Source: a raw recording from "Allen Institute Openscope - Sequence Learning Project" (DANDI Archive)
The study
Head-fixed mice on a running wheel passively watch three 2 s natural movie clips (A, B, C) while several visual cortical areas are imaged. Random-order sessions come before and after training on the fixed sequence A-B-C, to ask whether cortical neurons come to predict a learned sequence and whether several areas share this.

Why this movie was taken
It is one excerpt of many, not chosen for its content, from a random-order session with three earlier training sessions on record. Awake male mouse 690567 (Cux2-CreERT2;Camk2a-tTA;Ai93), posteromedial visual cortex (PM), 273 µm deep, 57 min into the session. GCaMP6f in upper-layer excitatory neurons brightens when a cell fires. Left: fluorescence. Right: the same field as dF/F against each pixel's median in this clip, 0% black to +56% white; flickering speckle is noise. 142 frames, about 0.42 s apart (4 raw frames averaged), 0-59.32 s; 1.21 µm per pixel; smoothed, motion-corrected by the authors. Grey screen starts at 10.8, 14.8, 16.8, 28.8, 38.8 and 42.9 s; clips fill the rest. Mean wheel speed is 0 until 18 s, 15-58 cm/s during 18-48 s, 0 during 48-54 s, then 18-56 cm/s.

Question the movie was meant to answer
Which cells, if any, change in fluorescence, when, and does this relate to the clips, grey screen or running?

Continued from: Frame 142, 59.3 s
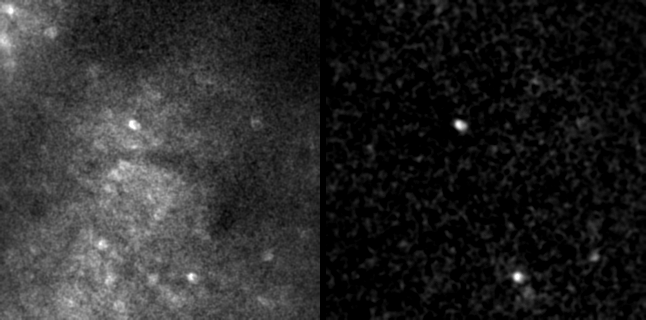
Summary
Upper-layer excitatory neurons in PM fire in short bursts. Calcium entering with each burst brightens GCaMP6f, which fades as calcium is cleared. Throughout the minute, small groups of cells took turns while most stayed quiet. With the mouse still, isolated cells fired from 0.8 s, and two surged together at 2.5 and 4.2 s. One of them, beside the dark upper region, fired almost without pause from 10.1 to about 20.6 s, through clips and 4 s of grey, then faded as running set in; a separate cell 14 µm away fired from 21.9 s. At 19.4-20.2 s, just after running and clip A began, the neuropil brightened by up to 7% with several cells, then settled. During running, activity moved between cells near the band (24.4-27.3 s), in the corner cluster (31.1 s) and elsewhere. Bursts continued at rest (48.8-53.8 s) and after running resumed. Smaller field-wide changes in background, present even in dark tissue, followed the clips and are probably screen light; tissue position and detail stayed steady, giving no sign of focus shifts.

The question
Partly answered. Individual neurons change, and when is clear: for example the cell beside the dark region from 10.1 s, the band-edge neuron at 24.4 s, the cell below the band at 45.4 s and two others at 59.3 s. Grey matters on average: all six grey periods held fewer active cells than the clips did, roughly half as many or fewer, although isolated cells still fired in grey (29.4 and 39.5 s) and two other PM recordings showed no significant difference. Running made no consistent difference to the number of active cells. Clip tuning is suggested for a few cells. The best case, a small neuron below the band, fired clearly in five of twelve B showings, always about 1 s in, and in no other stimulus. Chosen afterwards from dozens of cells, it is a candidate only. Sequence learning cannot be tested here.

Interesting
1. The cell beside the dark region stayed active for about 11 s, far longer than other bursts, with a dip at 15.1 s and a new surge during grey. This could be persistent firing or abnormal calcium handling. A thin process brightened with its surges, perhaps its dendrite. Long duration: sure; cause: unsure. Targeted electrophysiology would test it.

2. Touching band-edge neurons, 17 µm apart, followed different time courses at 26.1-27.3 s, whereas close pairs above the band brightened together at 36.2 s and 49.2-49.6 s, sharing one member. Neighbours may differ in how much input they share. Moderately sure for the band edge; less for the pairs. Pairwise correlations across repeats would test it.

3. The neuropil rise at 19.4-20.2 s was the only one of its size. It scaled with labelling and spared the dark region, so it was real calcium, perhaps arousal at running onset combined with a clip after long grey. Epileptiform events occur in some GCaMP6 lines, including one of seven Cux2;Camk2a-tTA;Ai93 mice, but are brief, recurrent and typically absent from visual cortex [PMC5604087], so a single event lasting about a second fits them poorly. Moderate confidence. Pupil tracking, more running onsets and local field potentials would help.

